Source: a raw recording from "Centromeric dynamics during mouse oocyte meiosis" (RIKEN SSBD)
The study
The collection holds confocal time-lapses of mouse oocytes in meiosis, concerning SUMO, PIAS ligases, Sgo2 and PP2A at centromeres, and centromeric cohesion.

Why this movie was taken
It is one of a set in which oocytes express one mEGFP-tagged PIAS protein each (PIAS1, 2, 3 or 4), presumably to compare where they localise. The caption says PIAS1; the file name says only "PIAS". No drug or other treatment is recorded. Left panel: fluorescence, a maximum projection of 17 planes 1.5 µm apart, so depth is lost. Green is mEGFP-PIAS1; magenta is not named for this set and is probably H2B-mCherry (chromosomes). Right panel: transmitted light, middle plane only. 0.166 µm per pixel, each panel about 43 µm wide; 220 frames, about 3.03 min apart, 0 to 663.3 min. The meiotic stage at the first frame is not recorded. Images are smoothed, gamma 0.8, with one fixed contrast per channel, so a weak channel can show mostly background; bleaching is uncorrected. Jumps of the whole field are probably the microscope re-centring. The recording was not selected for what it shows and may be uneventful.
Question the movie was meant to answer (inferred): where is mEGFP-PIAS1 in the oocyte relative to the chromosomes, and does its distribution change over time?

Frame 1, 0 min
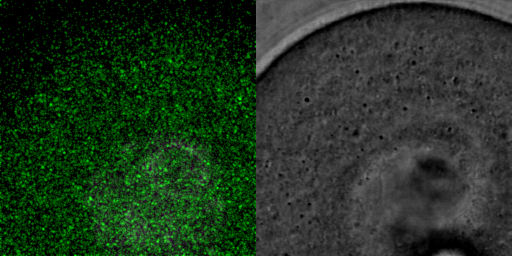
This is a fully grown mouse oocyte, a very large cell bounded by its cortex and the surrounding zona pellucida. Its cytoplasm is packed with organelles and small vesicles or lipid droplets. Such oocytes wait in prophase I with intact nuclei, the germinal vesicles, held there by high cAMP and low CDK1 activity. When CDK1 is activated, the nuclear envelope breaks down, chromosomes condense, a spindle forms and the first division expels a polar body. PIAS proteins are E3 ligases that help attach SUMO to targets, many of them chromatin-bound. The experiment asks where tagged PIAS1 sits relative to the chromosomes and whether that changes.

The oocyte still appears to be in prophase: a smooth, organelle-poor round region deep in the cytoplasm looks like the germinal vesicle, and the dark body inside it is probably the nucleolus. The refractile sphere beside it may be an oil droplet left by microinjection. The probable H2B-mCherry gives only a faint haze over the nucleus, with no condensed chromosomes resolved. The mEGFP-PIAS1 signal is weak and grainy but clearly nuclear: it is about 1.6 times brighter over the germinal vesicle than over nearby cytoplasm, so the oocyte is importing or retaining the fusion in its nucleus. The weakness suggests low expression; if mRNA was injected recently, translation may only be starting.

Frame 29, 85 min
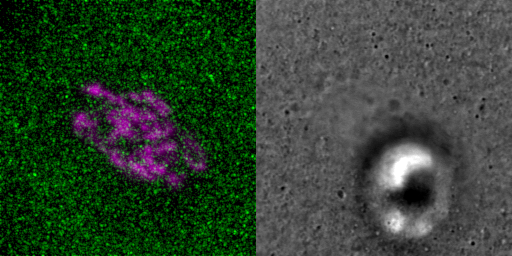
The oocyte has left prophase I arrest: its germinal vesicle broke down between 64 and 70 min. Until 64 min the nucleus kept a sharp boundary and held two dense, round nucleolar bodies. At 67 min the boundary is fading, and by 73 min both it and the bodies are gone, leaving only an indistinct clear patch. The abruptness fits CDK1 activation, which is known to disassemble lamina, pores and nucleoli together.

mEGFP-PIAS1 reports an earlier step. Through 58 min it is nearly twice as bright in the nucleus as in the cytoplasm and partly overlaps the chromatin, including a bright clump and the rims of the nucleolar bodies. It falls at 61 min and by 64 min drops below the cytoplasmic level, while the boundary is still visible. The nuclear pores had therefore probably become leaky first, letting the pool dilute into the cytoplasm. Afterwards the chromosome region stays about 20% dimmer than its surroundings.

Chromatin was already gathering into irregular clumps at 58 min. By 70 min the probable H2B-mCherry is much brighter, as condensation packs the histones tightly, though continuing translation may add to it. By 85 min thick, rod-like chromosomes form an elongated cluster, probably because microtubules are starting to organise them; no spindle is visible. Pale PIAS1 specks over the chromosomes do not stand out from noise.

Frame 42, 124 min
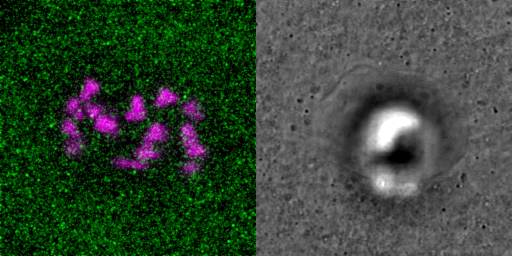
The oocyte has entered prometaphase I, resolving its tangled chromatin into separate, compact chromosomes. The cluster opens between 91 and 103 min; by 112 min short, thick bodies, probably bivalents (paired homologues joined by crossovers), stand apart, and then move only modestly. About fourteen patches are distinguishable, fewer than the expected 20 bivalents, as projection makes some overlap. Condensin-driven shortening probably compacts them. The earlier elongation did not persist as a stable axis, so it is weak evidence for spindle organisation.

A fine boundary now encloses an oval, organelle-poor zone whose width matches the chromosome spread. In other mouse oocytes, microtubules push bivalents outward onto a ball-like early spindle; that could explain this dispersal, with membranes and organelles excluded around it. Microtubules are unlabelled, however, and no bipolar spindle or metaphase plate is visible.

mEGFP-PIAS1 stays about a quarter dimmer across the chromosome region than in the surrounding cytoplasm, as if most of the fusion is cytoplasmic and thinned out of this zone, although the oil droplet also displaces cytoplasm there. Chromosomes carry no consistent foci, so centromeric or chromosomal enrichment is still not supported.

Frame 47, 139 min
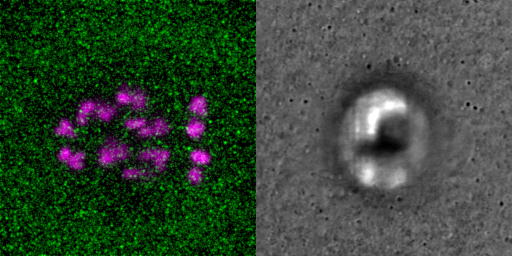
The oocyte remains in prometaphase I, and its bivalents are moving individually rather than settling onto a metaphase plate. A small group at the upper side of the cluster slides steadily away from the row of bivalents at one end. Their separation grows from roughly 4 to 12 µm between 124 and 136 min, then barely changes. The central and lower bivalents largely hold their positions relative to that row, so drift of the whole oocyte cannot explain this. Motors and growing microtubules probably move these chromosomes around the early spindle, although depth motion hidden by projection could contribute.

Four bivalents stay stacked at the end of the cluster, but with others scattered some 25 µm across, this is no equator. Several bodies now look two-lobed, as paired homologues would.

The fine boundary fades, but the droplet's outline changes too, so a focal shift is as likely as membrane dispersal. mEGFP-PIAS1 still shows no persistent chromosomal foci; isolated bright specks do not last between frames.

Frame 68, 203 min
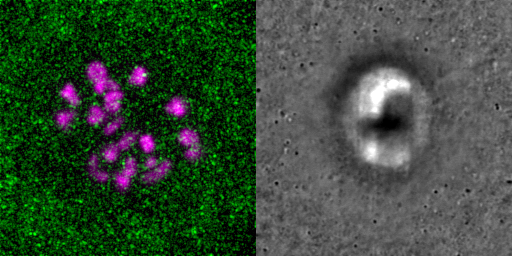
The oocyte is still in prometaphase I about 2.2 hours after germinal vesicle breakdown, with its bivalents being rearranged but not aligned. The four-bivalent row splits first: by 151 min its two halves are about 9 µm apart, up from 5. Between 170 and 194 min the upper pair separates further, from about 5 to 8 µm. Meanwhile the opposite side draws into looser groups and the cluster rounds up, from roughly 26 × 17 to 25 × 22 µm. The row was therefore transient, not a forming plate.

Different neighbours separating at different times suggests individual microtubule-driven movements, probably before stable bi-orientation. Rotation of the cluster could contribute, since depth is lost. The oil droplet overlaps the cluster in projection, so it may also obstruct spindle assembly.

mEGFP-PIAS1 still lacks convincing chromosomal foci; pale specks on a few bivalents do not persist. The signal is now about 30% weaker around the chromosomes than in the outer cytoplasm, somewhat more than just after breakdown. Exclusion from a growing spindle region would do this, but cytoplasm displaced by the droplet could also explain it.

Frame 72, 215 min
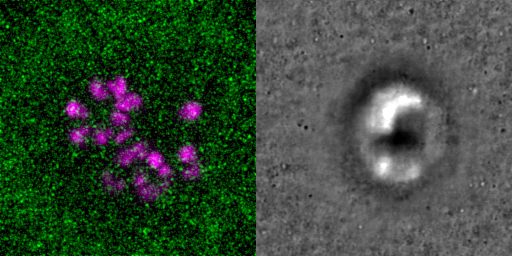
The oocyte is still in prometaphase I, and its bivalents continue to move independently without forming a metaphase plate. A bivalent at the upper edge of the cluster travels inward, closing its gap with a central neighbour from about 5.6 to 2.6 µm between 203 and 212 min, and joins that group by 215 min. At about 0.3 µm per minute, this is probably microtubule-based transport.

On the far side, the lone upper bivalent and the pair below it separate further, from about 5.4 to 7 µm, mostly by 209–212 min. The pair meanwhile draws about 1.5 µm closer to the cluster's interior. Because neighbours move in different directions, whole-oocyte drift cannot explain this, although cluster rotation might contribute. The lowest chromosomes look fainter, more likely from depth or droplet scattering than decondensation.

mEGFP-PIAS1 still shows no lasting chromosomal foci. Its deficit of roughly a quarter around the chromosomes persists, but spindle exclusion and droplet displacement still cannot be told apart.

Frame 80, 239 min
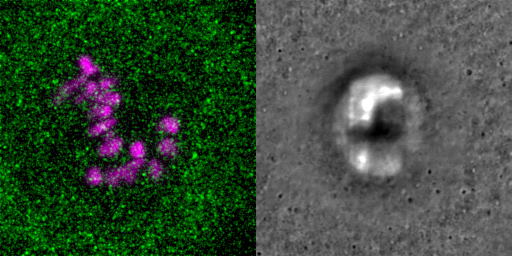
The bivalents are gathering into a curved file, the first clear change in their overall order since they scattered, although this is still prometaphase I. The loose ring on one side of the cluster persists at 224 min, then closes mainly between 227 and 236 min into a narrow column that runs into a row below. On the far side, the lone bivalent approaches its pair unevenly, from about 7 to 3.6 µm apart, reversing their earlier separation, while the pair's outer member moves toward the row.

In other mouse oocytes, bivalents form a prometaphase belt around the early spindle before bi-orientation; this curve, nearly three hours after breakdown, could be one seen obliquely. But it also follows much of the oil droplet's edge, so the droplet may be diverting microtubules and chromosomes. A faint, elongated body beside the column may be a stretched bivalent or overlapping ones out of focus.

mEGFP-PIAS1 still shows no lasting chromosomal foci, only the ambiguous deficit around the cluster.

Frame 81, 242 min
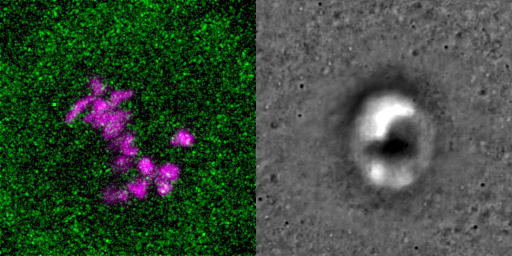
The oocyte remains in prometaphase I, and the far-side bivalents rearrange again without breaking the curved file. After allowing for a shift of about 3.6 µm shared by the droplet and most chromosomes, probably re-centring or oocyte drift, the lone bivalent keeps its place. Its nearest partner moves toward the lower row and joins the neighbour below. The partner's gap from the lone bivalent widens from about 4 to 6 µm within 3 min. This is faster than earlier movements and probably microtubule-driven, though depth motion could contribute.

The faint body beside the column is now a sharper rod about 5 µm long, favouring a single stretched bivalent over out-of-focus overlap. Opposing pulls on its homologues might stretch it, but this is one chromosome without labelled kinetochores. The top and lowest bivalents dim as the rod brightens, suggesting tilt or a focal change rather than altered compaction.

mEGFP-PIAS1 remains noisy; pale specks on several bivalents are not yet shown to persist.

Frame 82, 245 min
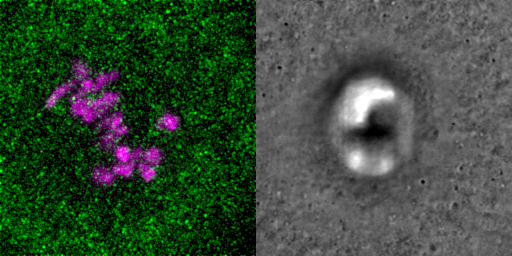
The oocyte stays in prometaphase I, with the curved file of bivalents largely holding. Droplet and chromosomes shift together by about 4 µm, again probably re-centring or whole-oocyte drift. After allowing for this, the lone bivalent stays about 6 µm from its nearest partner, so their rapid separation has paused.

The clearest rearrangement is in the lower row: its brightest bivalent moves about 1 µm away from the far-side pair and closer to the bivalent below. A faint body shows between it and the pair, more likely through tilt or depth than new arrival.

The rod beside the column keeps its length and direction, supporting a real stretched bivalent. Two other elongated bodies in the upper group lie nearly parallel to it and roughly across the file. Bivalents pulled toward opposite poles would look like this, hinting at a local spindle axis, but without labelled microtubules or kinetochores this is a guess.

mEGFP-PIAS1 specks on the lone bivalent and pair do not persist, consistent with noise.

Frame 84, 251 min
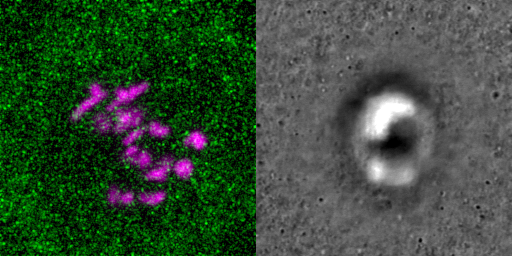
The oocyte remains in prometaphase I, and its curved file of bivalents is breaking up at two points rather than tightening into a plate. One bivalent leaves the central column toward the lone far-side bivalent, closing their gap from about 9 to 6.5 µm, mostly by 248 min. The far-side pair also splits: one member probably travels to the lower end of the cluster, widening the pair's gap from about 3 to 7 µm, while the other closes slightly on the lone bivalent. Opposite motions among neighbours exclude whole-oocyte drift and point to individual microtubule-driven transport, although depth motion could contribute.

The two lowest bivalents now lie apart from the file, drawn out end to end. They may be under tension, but their long axes differ from those of the still-elongated upper bodies, weakening the earlier hint of one shared spindle axis. The rod now meets its top neighbour, possibly only in projection.

mEGFP-PIAS1 still shows no convincing chromosomal foci.

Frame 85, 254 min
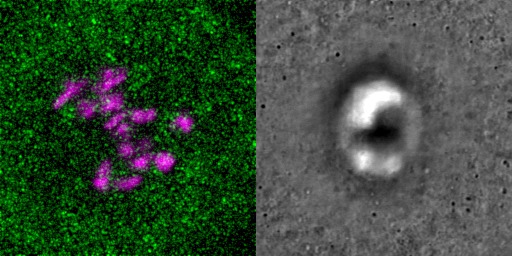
The oocyte remains in prometaphase I, and its curved file of bivalents loosens further. Droplet and chromosomes share a shift of about 3 µm, probably re-centring or oocyte drift. Beyond this, a bivalent in the central column moves about 2 µm toward the upper group, so the gap to the next bivalent below widens from roughly 2 to 3.5 µm. On the far side, the lone bivalent and its nearest partner separate from about 5 to 7 µm, undoing their recent approach.

The lowest two no longer lie end to end: one swings from lying across the cluster to pointing along it, while the other moves about 1 µm closer. So rapid a turn weakens the idea that steady opposing tension held them, and fits unstable, probably changing microtubule attachments, though tilt in depth could mimic rotation. The rod keeps its direction.

mEGFP-PIAS1 still forms no convincing chromosomal foci.

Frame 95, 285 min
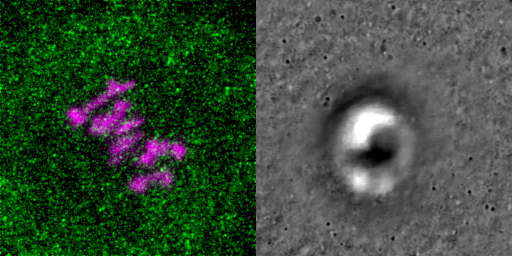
The oocyte is now building order across its prometaphase I chromosomes: the bivalents form an oblique band and most lie parallel, stretched across its length. This emerges gradually from about 260 min and is clear by 276 min. It revives the idea of a shared spindle axis that recent notes had weakened. Homologues pulled toward opposite poles would produce this pattern, so many bivalents are probably becoming bi-oriented, with the spindle running across the band.

The far-side pair converges from about 7 to 3.5 µm by 264 min. Mainly after 276 min, the two approach the band, ending in line with different neighbours, although it is not yet an even plate. The two lowest bodies merge into one rod by 260 min, which draws out to about 8 µm at 270 min, parts into a compact body and a rod at 273 min, then closes up; it is therefore probably two bivalents end to end. The roughly 11 µm upper dumbbell likewise forms when two separate bodies meet by 276 min, so it too is more likely two bivalents than one extremely stretched one.

The band crosses the oil droplet in projection rather than following its edge, weakening the idea that the droplet shapes it. Its centre also shifts about 3 µm relative to the droplet. mEGFP-PIAS1 specks on chromosomes still do not persist.

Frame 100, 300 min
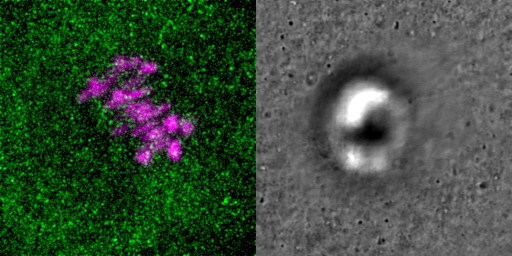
The oocyte remains in prometaphase I and keeps its oblique band of bivalents: the central ones still lie parallel, stretched across it. This persistence supports a stable spindle axis, probably with many central bivalents bi-oriented, though spindle and kinetochores are unlabelled. The gap between central and lower groups closes by 291 min, making the band more continuous. The whole band also moves about 3 µm away from the oil droplet, mostly after 291 min and roughly along the stretch axis. This could be the start of spindle migration, but with no cell edge in view the droplet itself may be moving.

The band's ends remain unsettled. The upper dumbbell shortens from about 11 to 7 µm, mostly between 288 and 297 min, as its outer lobe moves toward the band. That lobe becomes elongated itself, as expected of two bivalents end to end. Lower down, one body strays about 5 µm from its neighbour by 291–294 min, then returns to within 3 µm, while the lowest two lobes spread from about 3 to 5 µm. These opposing motions probably reflect attachments still being corrected; projection could contribute. No homologues clearly part into two sets, so anaphase has not begun.

mEGFP-PIAS1 specks over bivalents still change between frames, so enrichment is unproven.

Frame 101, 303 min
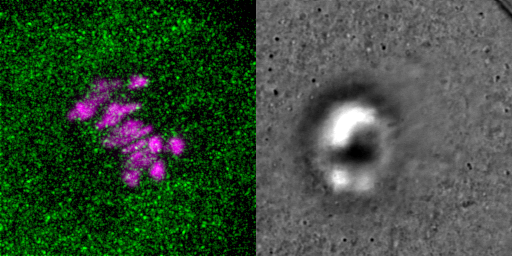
The oocyte is still in prometaphase I, holding its oblique band while chromosomes at both ends shift. Once a roughly 4 µm movement shared with the droplet is discounted (re-centring or oocyte drift), the central bivalents keep their positions and parallel stretch, consistent with a stable spindle axis.

At the upper end, the compact outer body moves about 1 µm away, opening a gap from its neighbour. This further favours two separate bivalents over one stretched dumbbell. Lower down, the outermost body separates from the bright one beside it, from about 2.7 to 3.7 µm, while the lowest two draw slightly closer. Such small, opposing movements probably reflect attachments still adjusting, though tilt could contribute; there is no coordinated separation of homologues.

The oocyte's edge now enters a corner of the field, and mEGFP-PIAS1 signal drops near it. This suggests some of the grainy signal is genuinely cytoplasmic fluorescence, although autofluorescence or uneven illumination could contribute. Chromosomal enrichment remains unproven.

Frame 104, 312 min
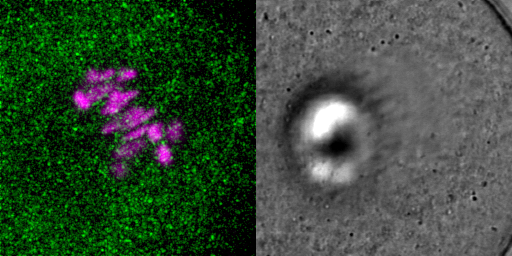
The oocyte appears to be moving its whole chromosome band toward the nearest cortex, continuing the shift away from the oil droplet that began before 300 min. The bivalents move together by about 3 µm relative to the droplet, roughly 0.3 µm per minute. The cell edge, now in view, shifts much as the droplet does, so whole-oocyte drift or re-centring alone cannot explain this. Movement runs approximately along the direction in which bivalents are stretched. In other mouse oocytes, actin drives the spindle outward at this stage (PMC6959240), about four hours after breakdown; early spindle migration is therefore likely, though spindle and actin are unlabelled.

The central bivalents stay parallel. At the lower end, two bodies spread from about 4.5 to 8 µm apart across the band, perhaps under opposing pulls, but homologues do not separate throughout, so anaphase has not begun.

mEGFP-PIAS1 still shows no convincing chromosomal enrichment.

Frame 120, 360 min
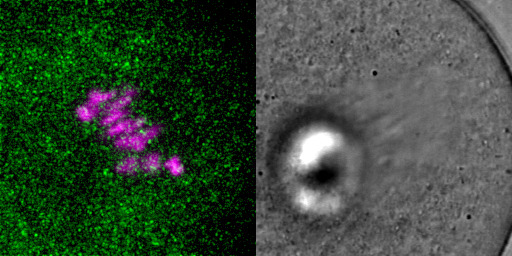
The oocyte's chromosome band has almost stopped advancing on the nearest cortex. It moves roughly another 3 µm relative to the oil droplet, in two steps, before about 333 min and after 348 min. Yet its centre stays about 23–24 µm from the cell edge from 324 min on. Part of the apparent movement is therefore probably the droplet's own, and any cortical approach here is slight.

A smooth, organelle-poor zone with fine oblique streaks lies between the droplet and cortex, next to the band. The streaks run nearly parallel to the stretched bivalents and persist, so they probably reflect aligned spindle fibres: independent, label-free support for the proposed axis, although droplet optics could contribute.

The lower end detaches: from 336 min three bodies form a short row, separated from the main band by a gap that persists. Bivalents are therefore not all aligned nearly five hours after breakdown, and no coordinated homologue separation indicates anaphase.

mEGFP-PIAS1 remains dim toward the cortex, partly reflecting cell geometry; pale chromosomal specks remain inconsistent.

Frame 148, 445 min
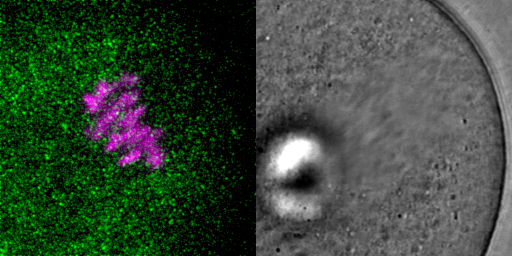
The oocyte has probably reached metaphase I, bringing its last stray bivalents into one compact plate about 6.3 hours after breakdown. The detached lower row rejoins by 376 min, leaving one bivalent outside. It lies about 4 µm off the band at 388 min and has merged with the lower end by 403 min. From 418 min the chromosomes form a continuous stack of parallel, stretched bodies, and the band shortens from roughly 20 to 16 µm. This suggests most bivalents are bi-oriented, with homologues pulled oppositely but still held together. No anaphase is visible.

The chromosomes are also now clearly approaching the cortex. The plate moves about 3.5 µm outward relative to both droplet and cell edge, from about 23 to 19.5 µm from the edge. The gain is gradual, near 0.04 µm per minute, and runs along the stretched axis. The chromosomes overlie the streaked, organelle-poor zone, supporting slow transport of a whole spindle, probably actin-driven.

mEGFP-PIAS1 specks over chromosomes still vary between frames, so enrichment is unproven.

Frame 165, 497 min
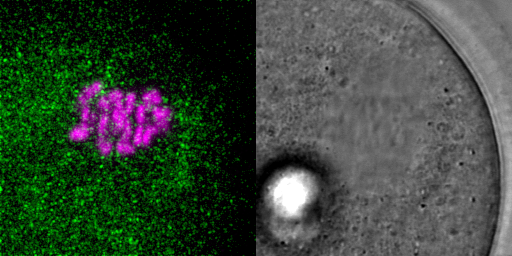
The oocyte is rotating its whole metaphase I spindle. The plate turns steadily by roughly 45° in 52 min, so the bivalents' stretched axis, which had pointed broadly toward the nearest cortex, now lies much closer to parallel with it. The fine streaks in the organelle-poor zone turn the same way and now extend beyond both faces of the plate, strengthening their reading as spindle fibres and weakening droplet optics as the cause. The chromosomes' position around the droplet changes by only about 10°, so simple rotation of the whole oocyte cannot explain this. Unequal actin or cytoplasmic forces on the two poles could.

Outward progress continues during the turn: the plate's centre goes from about 19.5 to 17 µm from the cell edge, no slower than before, although its axis no longer points that way. The spindle is therefore moving partly sideways rather than pole first. Outer bivalents splay at both plate ends, clearest at 472–488 min, possibly because the plate also tilts. Homologues do not part into two sets, so anaphase has not begun.

mEGFP-PIAS1 still shows no persistent chromosomal foci. A strip of it brightens from about 488 min in the granular cytoplasm between the plate's outer end and the cortex, probably cytoplasm packed beside the spindle.

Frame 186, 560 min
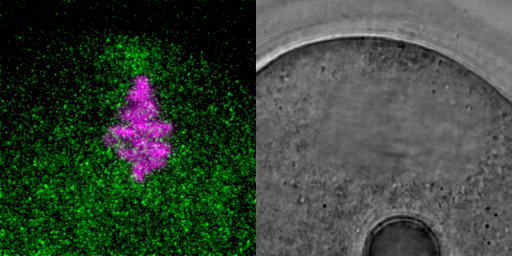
The oocyte is still in metaphase I about 8.3 hours after breakdown, and its spindle now lies nearly parallel to the nearest cortex. The plate turns by about 90°, mostly before 539 min. Its position shifts in the same direction, by about 55° around the oil droplet and about 40° around the cell centre, so the whole oocyte probably rolled. The remainder, roughly 35–50°, implies that the spindle also rotated within the cytoplasm. Streaks in the elongated clear zone turn to match the stretched bivalents, supporting this orientation. The plate gains about 2–3 µm toward the cortex, mostly by 518 min, bringing its outer end within about 6–7 µm in projection. It tapers into a diamond, but homologues have not parted, so there is no anaphase.

The subcortical mEGFP-PIAS1 strip becomes indistinct around 512–518 min as the plate turns, then reappears as a compact patch between the plate's new outer end and the cortex, lasting from about 536 min. Granular cytoplasm lies in the same place, so cytoplasm or autofluorescent organelles packed beside the spindle could explain it. The surrounding spindle region is dimmer, supporting exclusion of cytoplasmic signal. Specks over chromosomes remain inconclusive.

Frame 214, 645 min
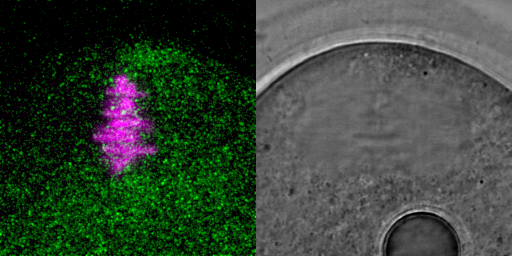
The oocyte remains in metaphase I about 9.7 hours after breakdown, holding its bivalents on one plate rather than entering anaphase. The bivalents still stretch parallel to the nearest cortex, and short dark bars at the plate in transmitted light match their position and direction, so these are probably bivalents or their attached fibres. A lobe juts toward one pole at 575 min and is back in line by 603 min; with later small protrusions, this suggests fluctuating pulls or tilt. Homologues stay joined, probably because the spindle checkpoint still restrains APC/C. Two other PIAS-expressing oocytes of the study enter anaphase I about 7 hours after breakdown, but two more have not done so by about 10 hours, so this one is late yet not exceptional under these conditions.

The spindle slides along its own axis by roughly 5 µm relative to the droplet and cell outline, partly early and most clearly after 630 min. Its clear zone moves with it, while its outer end stays about 5–6 µm from the cortex.

The mEGFP-PIAS1 patch stays with the granular subcortical cytoplasm as the plate moves away, supporting a cytoplasmic rather than chromosomal source. A pale speck on one bivalent at 618 min does not persist.

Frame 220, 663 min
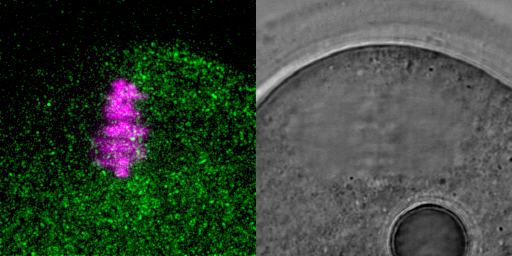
The oocyte ends the recording still in metaphase I, about 10 hours after breakdown, with every resolvable bivalent on the plate and no two sets of homologues moving apart. The bivalent jutting toward one pole near the inner end is still out at 651 min but largely withdrawn by 657 min, leaving that side of the plate smoother. The outermost bivalents look split at 654 min, merge, then look lobed again at 663 min. Such reversals fit fluctuating pulls or tilt, not the start of anaphase. The checkpoint probably still restrains APC/C, but its activity is not shown.

The plate's outer end stays roughly 5–6 µm from the cortex. The droplet itself moves about 2 µm toward the cortex, making it an unreliable reference for small spindle movements.

mEGFP-PIAS1 by the cortex now forms a thinner, more diffuse rim, consistent with shifting cytoplasm. The projected signal is also broadly higher over and beside the plate than over the half-spindle on one side. It does not follow individual bivalents and drifts off the plate's centre, so cytoplasm above and below the spindle is a likelier source than chromosomes. Specks over bivalents rarely last between frames, so the movie shows no stable chromosomal enrichment, though its weak signal cannot exclude a small pool.

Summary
A prophase-arrested mouse oocyte resumes meiosis when CDK1 activation breaks down its nucleus. Microtubules must then pull the paired homologues of each bivalent toward opposite poles before anaphase. Here nuclear mEGFP-PIAS1 was lost between 58 and 64 min, and the germinal vesicle boundary and nucleoli disappeared between 64 and 73 min, as chromatin condensed. Separate bivalents dispersed by 112 min, then moved individually, often reversing direction, until about 254 min, which suggests unstable attachments. From 260 to 276 min many became parallel and stretched, probably as a bipolar spindle gained control. The last stray bivalent joined by 403 min, and a continuous metaphase I plate was present from 418 min.

The chromosomes moved away from the oil droplet from about 285–300 min. Once the cell edge could be followed, they stayed about 23.5 µm from it until 360 min, then approached gradually, at roughly 0.05 µm per minute, to about 14–15 µm by 518 min, with little change afterwards. A streaked, organelle-poor spindle zone accompanied them. Between 445 and 539 min the spindle turned, partly with whole-oocyte rolling, and ended nearly parallel to the cortex. By 663 min, about 10 hours after breakdown, homologues had not separated and no polar body had formed.

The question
The movie answers this partly. Before breakdown mEGFP-PIAS1 was clearly nuclear, about 1.6–1.9 times the cytoplasmic level, and partly overlapped chromatin. It fell below the cytoplasmic level by 64 min, while the nuclear boundary was still visible, consistent with leakage and dilution into the cytoplasm. Afterwards the weak, grainy signal was mainly cytoplasmic and 20–30% dimmer around the chromosomes through prometaphase, although the droplet, cell geometry and autofluorescence contribute. A subcortical strip or patch from about 488 min followed granular cytoplasm. Specks over bivalents (215, 254, 360 min) were inconsistent between frames, so no stable chromosomal or centromeric enrichment was demonstrated. That is not evidence of absence: in another, less noisy oocyte of this study expressing mEGFP-PIAS1, discrete chromosomal foci strengthen during late metaphase I and are bright in anaphase I and after the first division. Here the signal was weak, depth and centromeres were not resolved, and anaphase was not sampled. The file name does not confirm PIAS1.

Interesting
1. *Metaphase I persisted without anaphase.* The plate lasted about four hours, with fluctuating outer bivalents. Among four other PIAS-expressing oocytes of the study, two divided about 7 hours after breakdown and two had not by about 10 hours, so the delay is not peculiar to this cell. Checkpoint signalling, light damage, the oil droplet or fusion expression could cause it. The absence of anaphase is certain by 663 min; its cause is not. Longer recordings with uninjected and mEGFP-only controls, Mad2 imaging and checkpoint inhibition would test this.

2. *The spindle ended parallel to the cortex.* Unequal actin or cytoplasmic forces on its poles might turn it; slow outward movement continued during the turn, so the two may be separable. The final orientation is well supported, but the mechanism is unknown. Labelled tubulin and actin, in oocytes with and without droplets, could separate spindle rotation from cell rolling.

3. *Chromosome order preceded a compact plate by over two hours.* Many bivalents lay parallel by 276 min, yet stragglers persisted until about 400 min. In other mouse oocytes, bivalents in the inner part of the spindle equator stretch earlier than outer ones (PMC12457643). Bi-orientation may therefore precede full alignment, with error correction continuing at the band's ends. I am moderately confident in the sequence, less in its cause. Kinetochore and microtubule labelling, cold-stable fibre assays and Aurora B/C inhibition could test it.

